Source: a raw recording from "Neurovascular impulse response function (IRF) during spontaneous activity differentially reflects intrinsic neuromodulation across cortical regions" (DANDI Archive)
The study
The authors use widefield imaging of dorsal cortex in awake, head-fixed mice to ask how spontaneous neuronal activity, blood signals and neuromodulator release relate, with pupil, whisking and body movement tracking arousal.

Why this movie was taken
One of many resting-state recordings; nobody chose it for its content and it may be uneventful. Female Thy1-jRGECO1a mouse with implanted cannula, window over one hemisphere, anterior up (possibly rotated or mirrored). Left: population neuronal calcium (jRGECO1a). Middle: GRAB-NE norepinephrine sensor. Right: total haemoglobin (blood volume). Same field; brighter is above and darker below each pixel's clip median. Display ranges: calcium -6.2 to +7.6% dF/F, GRAB -4.4 to +3.9% dF/F, haemoglobin -2.3 to +4.0 uM. Single cells are not resolved. No stimulus. The 54 s excerpt has 181 frames, 0.3 s apart; middle and right panels are sampled every 0.6 s, with alternate frames interpolated. Fluorescence is corrected for haemoglobin absorption, but vessel artefacts can remain; motion and bleaching are uncorrected. Pupil (% of eye diameter, recording median 47): 49 at start, 56-59 around 10-26 s, 37-43 from 36 s. Spatial scale not recorded.

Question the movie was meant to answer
How do calcium, norepinephrine signal and blood volume vary over space and time at rest, and does their relationship depend on neuromodulation?

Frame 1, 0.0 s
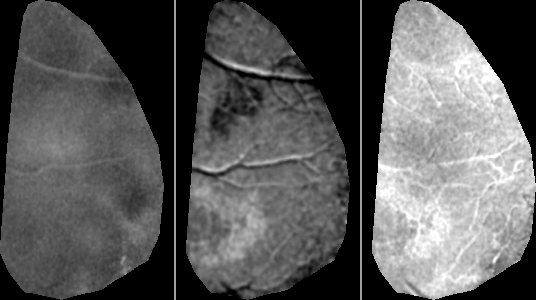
The dorsal cortex of one awake hemisphere is being followed as a coupled network of neurons, neuromodulatory input and blood vessels. Thy1-driven jRGECO1a reports pooled calcium from mainly excitatory pyramidal neurons, including their dendrites and axons. GRAB-NE reports extracellular norepinephrine, which in cortex comes from widely branching locus coeruleus axons. Haemoglobin reports blood volume. In other work, active neurons and their neighbours dilate arterioles, so blood volume rises about a second or more later, while norepinephrine can promote constriction and alter neuronal excitability. The recording tests how these influences combine as arousal drifts.

The cortex starts at intermediate arousal (pupil 49%, near the recording median), with blood volume and neuronal activity out of step. Haemoglobin is above its median almost everywhere, most strongly in branching surface vessels and posterior tissue near the straight, presumably medial edge, suggesting dilated vessels. Calcium is mostly slightly below median, least so in central medial cortex and lowest in a posterolateral patch. The high blood volume may therefore be left over from earlier activity or reflect systemic changes; one frame cannot tell. GRAB-NE is modestly low overall, lowest in an anterior medial patch and raised posteromedially, where residual haemoglobin signal could contribute. Its paired bright and dark vessel edges suggest motion, not release.

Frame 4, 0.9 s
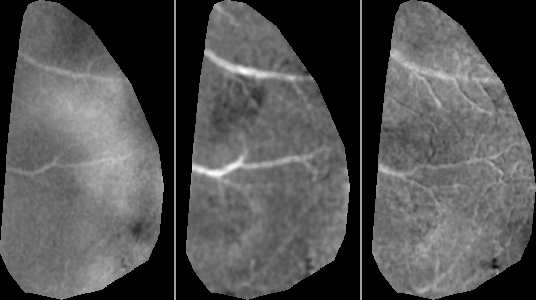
A wave of population activity starts in lateral cortex and spreads while blood volume falls. The posterolateral neurons that had the lowest calcium become the brightest patch by 0.6 s, and by 0.9 s the activity has broadened into a band reaching anteromedially, as the first patch fades and the anterior pole dips. Recurrent and long-range cortical connections probably carry this spread, perhaps with thalamic drive; the patch may include somatosensory cortex, but no areas are mapped here.

Haemoglobin drops steadily and almost everywhere toward its median, so the vessels are probably relaxing from an earlier or systemic dilation. The new calcium wave is too recent for its own blood response to be expected.

Norepinephrine shows no matching wave. The posteromedial GRAB-NE elevation fades alongside haemoglobin, which supports residual blood signal as a contributor, and the strengthening vessel signal is likewise more likely artefact than release. The low anterior medial patch persists, though weaker.

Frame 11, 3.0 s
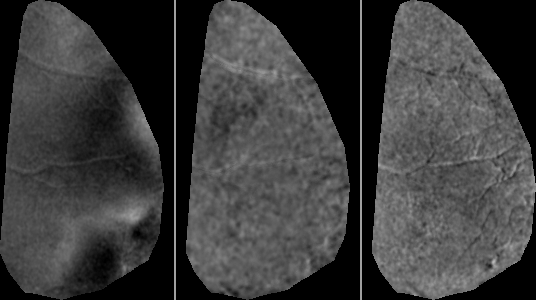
The first wave of cortical activity burns out and a second, more sharply patterned one begins. Calcium peaks in anterior-central cortex at about 1.2 s, then breaks into smaller patches that fade by 1.8 s. By 2.4 s a posterolateral focus is active. It extends posteriorly and by 3.0 s forms a bright strip, with another active patch at the lateral edge. Neurons between and behind these patches fall well below median, in territory that was active in the first wave. Reduced synaptic drive, local inhibition or post-burst adaptation could explain this alternation; calcium alone cannot separate them.

Blood volume slips just below its median at 1.2-1.8 s, rises a little above it at 2.4 s and settles back near it by 3.0 s. The small rise fits a delayed response to the first wave, but it is diffuse rather than band-shaped, so a systemic change is equally plausible.

GRAB-NE is highest during the blood dip, then falls by more than 1% across the whole hemisphere by 3.0 s, most in the anteromedial patch. Blood volume barely differs between these moments, so mirrored blood signal alone does not explain the fall. A brief drop in norepinephrine is possible, though other artefacts remain.

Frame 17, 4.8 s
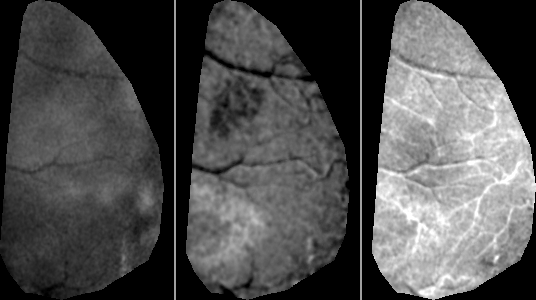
The second wave completes a lateral-to-medial sweep, then cortical neurons fall nearly silent together while blood volume surges. Active patches join along the lateral edge, peak there at 3.6 s around a less active centre, then give way at 3.9 s to broad central and medial activity as lateral cortex dims. By 4.2 s calcium is below median almost everywhere, which probably reflects a shared drop in synaptic drive; only weak posterior-central and lateral patches return.

Blood volume dips meanwhile, lowest in central medial tissue, then between 4.2 and 4.8 s rises strongly in branching surface vessels, probably arteries, and in surrounding tissue. It comes about a second after the calcium peak, and central medial cortex, active late, fills last. Both fit neurovascular coupling, though a systemic component could contribute.

GRAB-NE has two parts. Its overall level partly recovers at 3.6 s but is low again by 4.2 s, before the surge, so ebbing norepinephrine could be permitting dilation. The local pattern that comes with the blood, high posteromedially, low anteromedially and with large vessels turned dark, is more likely residual blood signal. In another mouse carrying a norepinephrine-insensitive sensor, medial tissue likewise brightens with blood volume and large vessels flip.

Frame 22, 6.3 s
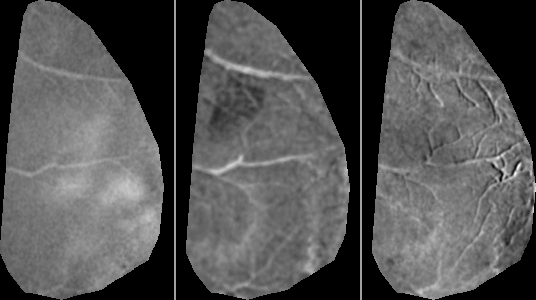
The blood surge peaks and drains while cortical neurons recover from their shared quiet period. Haemoglobin stays high to 5.4 s, strongest posteromedially, then falls near its median by 6.3 s. The branching vessels fade first, while the large transverse vessels, partly dark at 4.8 s, fill by 5.4 s and stay bright to 6.0 s. This order fits arterial dilation followed by filling of downstream veins, though vessel types are inferred. Paired edges on lateral vessels at 6.3 s suggest motion, not constriction.

Calcium recovers unevenly: a lateral patch is lowest at 5.1 s while posterior and central medial neurons rise. That same patch activates at 6.0 s and by 6.3 s is the brightest focus, alongside central medial and weaker anterior-central patches. Recovery from local inhibition or adaptation, or fresh thalamic drive, could explain the reversal.

GRAB-NE gives no clear sign of release. Its posteromedial elevation fades with haemoglobin, and its large vessels turn bright after those veins fill, again favouring residual blood signal. The anteromedial low patch outlasts the surge, so blood alone may not explain it.

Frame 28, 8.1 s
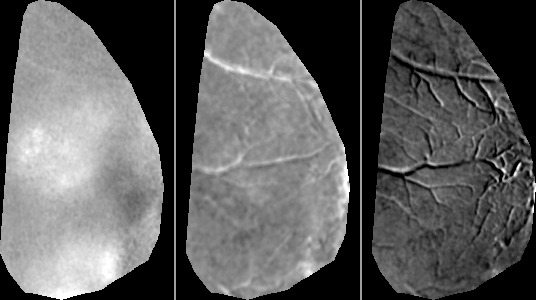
Central medial neurons now sustain the activity instead of passing it straight across the cortex, and tissue around them fills locally while blood volume elsewhere falls. The lateral focus peaks at 6.6 s beside a strong central medial one, then fades. Central medial calcium stays high through 8.1 s, probably through recurrent or thalamocortical drive, while a lateral patch drops below median. A brief lateral focus returns at 7.5 s, and by 8.1 s activity has strengthened in posterior cortex.

Haemoglobin reaches about its median at 6.6 s, partly recovers by 7.2 s, then falls again. The recovery is largest in central cortex, and by 7.8 s central medial tissue remains about 0.6 uM above its surroundings, roughly a second after the neurons there switched on. This small local difference fits neurovascular coupling, set against a systemic or norepinephrine-related fall. The paired dark and bright vessel edges suggest motion.

GRAB-NE brightens broadly to about 7.2 s and remains raised. Because it is high while haemoglobin partly recovers, simple mirroring fits poorly, and modest release is possible as arousal builds. The anteromedial low patch, however, vanishes as blood drops at 6.6 s, reviving a blood contribution there.

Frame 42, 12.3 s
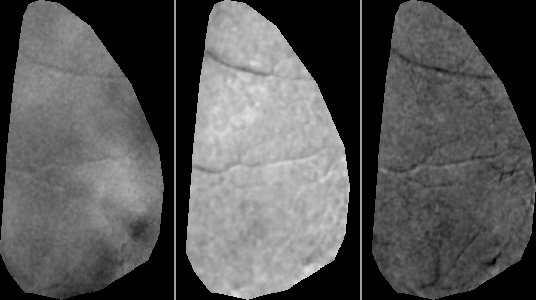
Rising arousal now probably brings broad norepinephrine release, while a strong cortical burst produces a weak, local blood response. GRAB-NE climbs across nearly the whole hemisphere from 8.7 to 10.2 s and is still high at 12.3 s, as the pupil dilates to 56-59%. Broad locus coeruleus projections would produce such a spread. The signal holds its plateau when haemoglobin partly recovers at 10.8-11.7 s, so simple mirroring fits poorly. The bright-to-dark vessel reversal remains artefact.

Central medial neurons intensify at 9.6 s, joined by a lateral arm and posterolateral foci. The burst peaks at 9.9 s, when calcium is well above median over most of the hemisphere. It stays strong around the medial core to 10.5 s and is almost gone by 11.7 s, leaving lateral activity that spreads inward by 12.3 s.

Blood volume is low at 10.2 s. At 10.8 s, fine central vessels and nearby tissue fill to about 1 uM above their surroundings, about a second after the peak, fitting local neurovascular coupling. The filling then fades and volume falls again, so norepinephrine-driven constriction may be opposing the dilation, though systemic changes could too.

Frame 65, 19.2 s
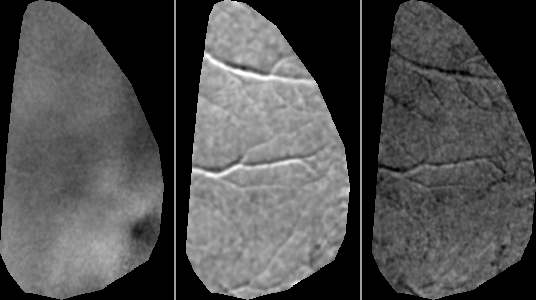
Under sustained arousal, cortical neurons fire in small, shifting patches until one strong central medial burst, passed on to posterior cortex, is answered by local filling in both places. A lateral focus at 13.5 s gives way to a compact, more central one by 14.7 s, with posterior and anterior-pole activity, and lateral and anterolateral patches follow. At 17.4 s central medial neurons flare together with a lateral focus, and by 18.0 s the activity has moved to posterior cortex. Shared thalamic or corticocortical drive probably links them. By 19.2 s the burst has faded, leaving a small, deeply quiet posterolateral patch.

Blood volume stays mostly low, with brief diffuse rises near 13.2 and 16.2 s. Central tissue then fills relative to its surroundings by 18.6 s, and posterior tissue by 19.2 s, each about 1.2 s after its own neurons fired. This matched order is strong evidence for local neurovascular coupling.

GRAB-NE stays mostly raised, consistent with continuing norepinephrine tone. However, it dips below its median at 16.2 s as haemoglobin rises, despite a wide pupil, so either tone fluctuates briefly or blood signal contaminates it. The sharp paired vessel edges suggest brain motion.

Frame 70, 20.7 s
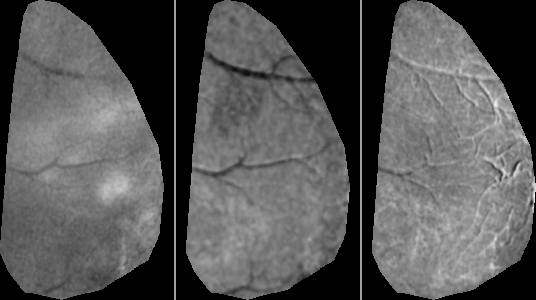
The local filling behind the posterior burst now broadens into a general refill, spreading from posterior and lateral cortex while the neurons there have already gone quiet. Posterior tissue is about 0.9 uM fuller than the rest by 19.8 s, branching posterolateral vessels stand out by 20.4 s, and blood volume is up across the field by 20.7 s, last in central medial cortex. The starting place and the lag of roughly 1.2-2.5 s fit dilation driven by the posterior burst at 18.0 s. Filling then reaches anterolateral cortex, where neurons were below median at 19.5 s, so spreading arterial dilation or a systemic rise probably adds to it.

Neurons just anterior to the quiet posterolateral patch flare at 19.5 s. A more central lateral focus then strengthens by 20.7 s with an anterolateral patch, too recent to explain this filling.

GRAB-NE falls and its anteromedial low patch returns as blood rises, again suggesting residual blood signal, though falling norepinephrine could contribute.

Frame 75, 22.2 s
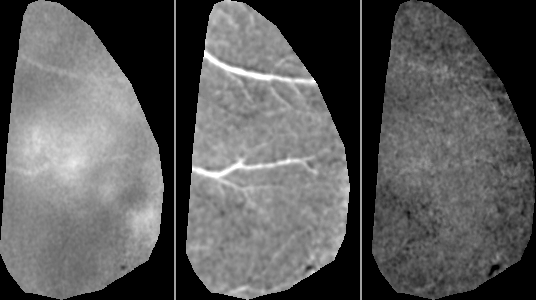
Activity builds in central medial neurons alongside the lateral focus while the refilled vessels empty unusually fast. A broad central medial patch strengthens from 21.0 s to a peak near 21.6 s, probably through shared cortical or thalamic drive, and the lateral focus persists within it until about 21.9 s. By 22.2 s the medial peak lies slightly more posterior, and a separate patch has strengthened at the posterolateral edge beyond a quiet gap.

Blood volume peaks at 21.0 s, when the large transverse vessels, probably veins, fill. It is still somewhat raised at 21.6 s and back at about its median overall by 22.2 s, lower in posterolateral and posterior tissue. Local dilations usually fade over seconds, so this abrupt, widespread loss suggests that a systemic change contributed more to the refill than I allowed at 20.7 s. Central medial tissue falls least and stays above its median, fitting an early local response to the new activity there.

GRAB-NE is lowest at the blood peak, especially anteromedially, then rises as blood drains. Norepinephrine-driven constriction is possible, but the size of this dip and its recovery within about 0.6 s favour a residual blood signal, particularly in the anteromedial patch, which may differ in sensor expression or optical correction.

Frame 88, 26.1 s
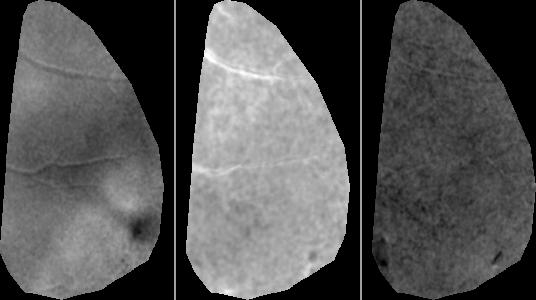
Central medial neurons finish their sustained activity with a brief, intense burst, and nearby vessels answer locally before blood volume drops again. Calcium dips at 22.8 s, then flares at 23.1-23.4 s in a chain of foci running from central medial toward posterolateral cortex, probably through shared thalamic or corticocortical drive. It is mostly spent by 24.0 s. Posterior neurons take over at 24.6-24.9 s, and by 26.1 s central cortex is well below median, while a lateral patch stays active beside a small, deeply quiet posterolateral one.

Against low blood volume elsewhere, central medial tissue and its branching vessel fill by 24.0 s, about 0.9 s after the burst begins. This spatial match fits neurovascular coupling, and earlier activity there from 21.3 s probably added to it, since central tissue had already kept more blood than its surroundings. The filling is gone by 26.1 s, so constriction or a systemic fall may be cutting it short.

GRAB-NE climbs broadly, and shows no central dip during the central filling. That favours some norepinephrine release while the pupil is wide, although its high points at 23.4 and 26.1 s coincide with low blood.

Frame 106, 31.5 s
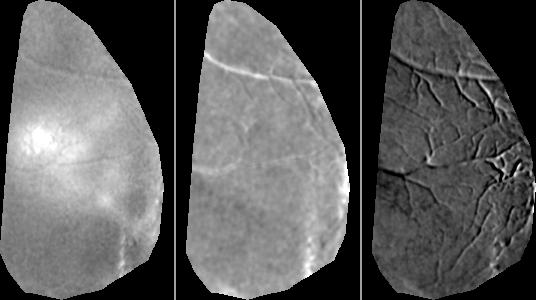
Cortical neurons shift from scattered patches to a strong burst that repeats the layout seen at 23.4 s. Calcium is low and patchy at 27.0 s. A lateral focus fires at 27.6 s, then lateral and posterolateral patches flank a quiet gap at 27.9 s. At 29.7 s a posterolateral focus curves around less active tissue, and at 30.0 s central medial and lateral neurons fire briefly together. After a nearly uniform state at 30.6 s, central medial neurons fire intensely by 31.5 s, with an arm reaching a small posterolateral focus. The recurrence suggests a preferred circuit, probably corticocortical or shared thalamic. Sharp vessel edges in haemoglobin and raised accelerometer readings in the 30-32 s bin suggest that body movement accompanies the burst.

Blood volume partly recovers by 27.6 s but remains mostly below median; the new burst is too recent for its own response.

GRAB-NE falls from 26.1 s as blood recovers. From 29.4 to 30.0 s, however, it rises across the hemisphere while blood volume also rises, which mirrored blood signal would not produce, so a brief norepinephrine release around the movement is possible. Its lateral edge flips bright, dark and bright, which is motion, also contaminating calcium there.

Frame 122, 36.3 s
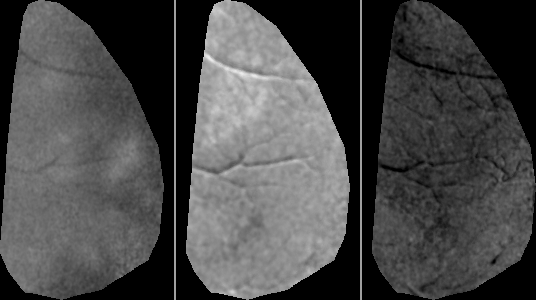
Central medial neurons fire a train of volleys, and the vessels among them fill locally before blood volume drops across the hemisphere. The first volley widens to its greatest extent at 32.1 s. Calcium subsides by 32.7 s, then central medial neurons fire again at 33.0 and 33.6 s, as intensely at the core but over a smaller area, probably through renewed recurrent or thalamocortical drive. Activity breaks into patches by 33.9 s. Lateral and posterior foci follow at 34.8 s, then a posterolateral band beside a quiet patch at 35.4 s. By 36.3 s most neurons are below median, with only weak lateral activity.

Central medial tissue and its branching vessel fill at 32.4-33.0 s, about a second after the first volley, repeating the local coupling seen at 24.0 s. The filling is mostly gone by 34.2 s despite the later volleys, so constriction or a systemic fall probably overrides it.

GRAB-NE rises modestly from 34.8 s, mainly anteriorly and centrally, as blood falls and the pupil becomes small. Residual blood signal is likely, but a posterior patch low in both signals shows that simple mirroring is incomplete; norepinephrine-driven constriction remains possible.

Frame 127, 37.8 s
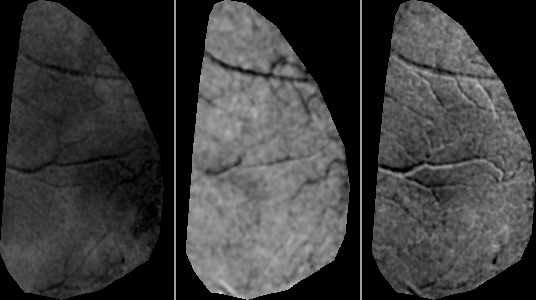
Cortical neurons pass activity around lateral and posterior cortex, then fall quiet together as blood volume recovers. The lateral focus strengthens at 36.6 s, and activity moves into a posterolateral band by 36.9-37.2 s, beside the small quiet patch seen before, while central neurons sink below median. A lateral patch returns briefly at 37.5 s. By 37.8 s calcium is low across the hemisphere, lowest laterally and posterolaterally. With the pupil now small, this probably reflects a shared loss of synaptic drive, as at 4.2 s, although the sharpened vessels suggest motion or residual blood signal deepens the drop.

Haemoglobin climbs diffusely to near its median by 37.2 s, then branching vessels, probably arteries, stand out by 37.8 s. Delayed dilation after the 34.8-35.4 s activity could contribute, but the breadth favours a systemic component or released constriction.

GRAB-NE falls as blood recovers, then rises slightly by 37.8 s without a matching blood fall. Ebbing norepinephrine would fit the small pupil, but blood contamination remains likely.

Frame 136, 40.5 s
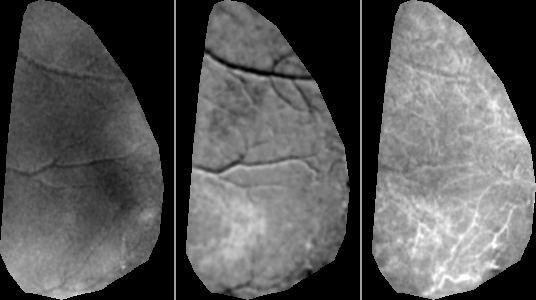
With arousal low, cortical neurons and vessels return to large, shared swings. From 38.4 s posterior and lateral neurons recover, and by 39.0 s anterior and anterolateral neurons join, while central medial neurons and a small posterolateral patch stay deeply quiet. Nearly all fall silent by 39.6 s, then posterior cortex leads the next recovery from 40.2 s. Shared thalamocortical drive alternating with reduced synaptic drive probably underlies this rhythm.

Blood volume rises by 38.4 s, drains by 39.6 s, then surges by 40.5 s, strongest in branching posterior vessels, probably arteries. This surge follows the posterior and lateral activity at 39.0 s by about 1.5 s and lags in quiet central tissue, as local coupling predicts. The rapid, widespread drain between surges suggests a systemic component too. Less norepinephrine-driven constriction may permit larger filling.

GRAB-NE's posteromedial elevation fades and returns with haemoglobin, and its anteromedial low patch reappears at 40.5 s, favouring residual blood signal in those places. Its overall level does not mirror the surge: it is low from 38.4 s and slightly higher, not lower, by 40.5 s as blood volume climbs.

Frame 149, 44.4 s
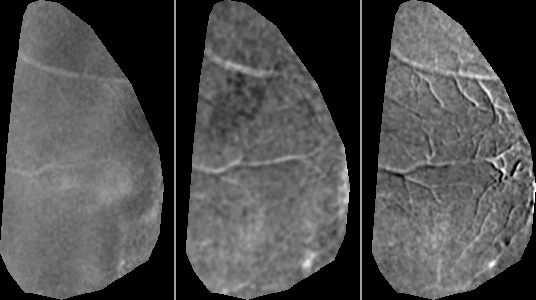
The blood surge peaks and mostly empties within about 1.5 s, while cortical neurons move from large shared swings to small, brief foci. Haemoglobin is highest at about 40.8 s, strongest posteriorly and posteromedially, and the central transverse vessel, probably a vein, fills as the surge begins to fade. Most of the gain has drained by 42.6 s; it partly recovers at 43.2-43.8 s, then falls again. Posterior activity that began at 40.2 s is too recent to explain most of the peak, and such a rapid, widespread drain again suggests a systemic component.

After a general lull, a posterolateral focus fires beside a deeply quiet patch at 41.7 s. Another lights just behind the transverse vessel at 43.2 s, then activity reaches the lateral edge at 43.8 s. Probably these are local thalamocortical events; none brings a distinct local blood response. By 44.4 s calcium is nearly even, while paired vessel edges indicate motion.

GRAB-NE falls sharply across the hemisphere at 41.4 s, just after the blood peak, and largely recovers by 42.0 s. A dip that brief may be lagging residual blood signal or motion, and ebbing norepinephrine at low arousal cannot be separated from it. The anteromedial patch is deep again at 43.8 s despite only modest blood volume.

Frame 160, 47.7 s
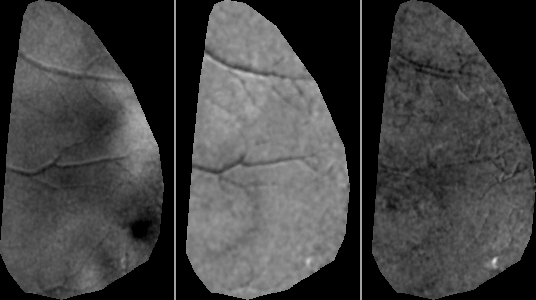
Lateral circuits take over from brief medial activity, producing one intense local volley while blood volume collapses across the hemisphere. Central medial neurons rise weakly at 44.7-45.0 s and again, more strongly, at 45.9 s, when the activity spreads broadly before fading by 46.5 s. By 47.1 s a posterolateral focus fires strongly beside a deeply quiet patch, while most neurons elsewhere are low. The focus is gone by 47.7 s and activity lies along the lateral and anterolateral edge. The quiet patch persists after its neighbour stops, so lingering inhibition or withdrawn drive fits better than suppression lasting only as long as the volley.

Blood volume eases to its median by 45.6 s, then drops abruptly by 46.2 s and remains low. This precedes the volley, whose own vascular response is not yet due.

GRAB-NE climbs from 44.4 s, at first with blood volume steady, and is already broadly raised at 45.6 s, before most of the blood loss. A brief norepinephrine release causing constriction is therefore possible despite the small pupil, but sharp vessel edges suggest motion, and the later mirrored levels keep residual blood signal possible.

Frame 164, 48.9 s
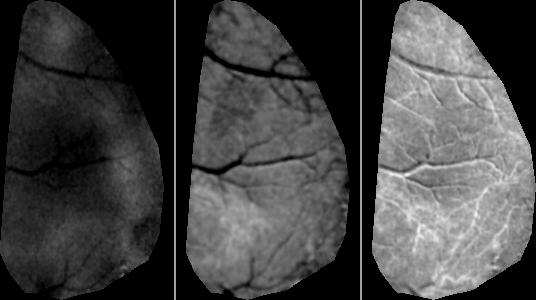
Cortical neurons fall nearly silent together while the collapsed vessels abruptly refill, another of the large shared swings seen at low arousal. The lateral activity fades by 48.0 s, calcium drops across the hemisphere at 48.3 s and is lowest at 48.6 s, probably through a shared loss of synaptic drive. By 48.9 s lateral and anterior neurons weakly recover while central cortex stays quiet. Because this recovery comes as blood volume climbs further, absorption by blood cannot explain the whole drop, though dark vessels show that it contributes.

Haemoglobin rises between 48.0 and 48.6 s over almost the whole hemisphere at once, from anterior to posterior cortex, and fills branching vessels, probably arteries, by 48.9 s. Only central tissue lags. The rise does not start where the posterolateral volley fired 1.2 s earlier; tissue there gains less than its surroundings. A systemic rise or coordinated arterial dilation therefore fits better than local coupling, although the lag in quiet central cortex still suggests some local influence.

GRAB-NE barely falls while the first half of this filling arrives, then drops broadly by 48.9 s, regaining its low anteromedial and high posteromedial pattern. Ebbing norepinephrine could be releasing constriction, but residual blood signal remains likely in the local pattern.

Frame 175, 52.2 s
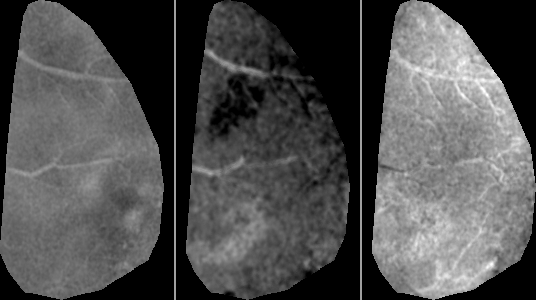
Lateral neurons drive two quick rounds of activity at low arousal, and a second blood surge follows from the same side. Calcium foci appear along the lateral edge and anterolaterally at 49.5 s, merge into one strong lateral focus at 50.1 s and spread along the edge by 50.4 s, while central and small posterolateral patches stay deeply quiet. Lateral activity collapses by 51.0 s, probably as synaptic drive is withdrawn. By 52.2 s calcium is nearly even, with small posterolateral foci flanking a quiet patch; bright vessels suggest residual blood signal inflates this recovery.

The earlier filling drains by 50.4 s, most in quiet central cortex. Haemoglobin then rises laterally and posteriorly at 51.0 s, about a second after the lateral peak, and almost everywhere by 51.6 s. Its origin fits neurovascular coupling, its breadth an added systemic component.

GRAB-NE sinks to its lowest anteriorly at 52.2 s, although blood has already begun to drain. Simple mirroring therefore falls short, and ebbing norepinephrine may contribute.

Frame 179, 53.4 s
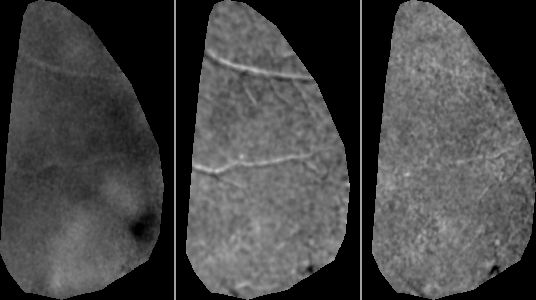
Cortical neurons fire a brief central volley, then activity moves to lateral and posterior circuits as the blood surge empties. Calcium flares at 52.5 s just behind the central transverse vessel, with a broad medial rise, and the focus is gone by 52.8 s. Neurons in the previously quiet posterolateral patch then activate and strengthen by 53.1 s, alongside a posterior band. By 53.4 s most neurons are below median, and a neighbouring patch, at the edge of the 53.1 s focus, is deeply quiet. The quiet zone therefore shifts between neighbours, probably through local inhibition or post-burst adaptation rather than a fixed defect.

Haemoglobin drains almost uniformly to near its median, again suggesting a systemic component; the central volley is too recent for its blood response to have fully developed.

GRAB-NE returns toward its median, losing both its anteromedial low and posteromedial high as blood drains. This weakens my case for ebbing norepinephrine at 52.2 s and favours lagging residual blood signal, though a small rise in norepinephrine remains possible.

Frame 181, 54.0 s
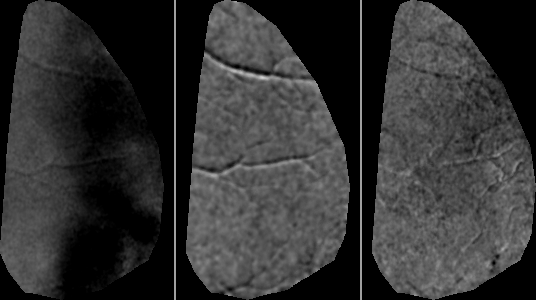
Neurons across the hemisphere fall below their usual level, most deeply in lateral and posterior cortex, so the shared quiet state is uneven rather than uniform. The posterior calcium band fades by 53.7 s, and the posterolateral focus weakens toward the lateral edge. By 54.0 s a broad trough, about 6% below median, runs from anterolateral through central to posterior cortex, absorbing the small quiet patch. Medial neurons, which dipped posteriorly at 53.7 s, have partly recovered and sit only about 2-3% below median, and the lateral and posterolateral edge is less depressed than the trough. Withdrawn thalamocortical or recurrent drive, with post-burst adaptation posteriorly, probably explains this. Increased blood absorption does not, because blood volume is falling.

Haemoglobin slips slightly below its median, mostly in central and anterolateral tissue. No filling has followed the 52.5 s central volley, so its response is weak, late or masked by a systemic fall.

GRAB-NE declines by nearly 1% alongside blood, contrary to simple mirroring and to the small norepinephrine rise I allowed at 53.4 s. Its paired vessel edges suggest motion, so ebbing norepinephrine remains uncertain.

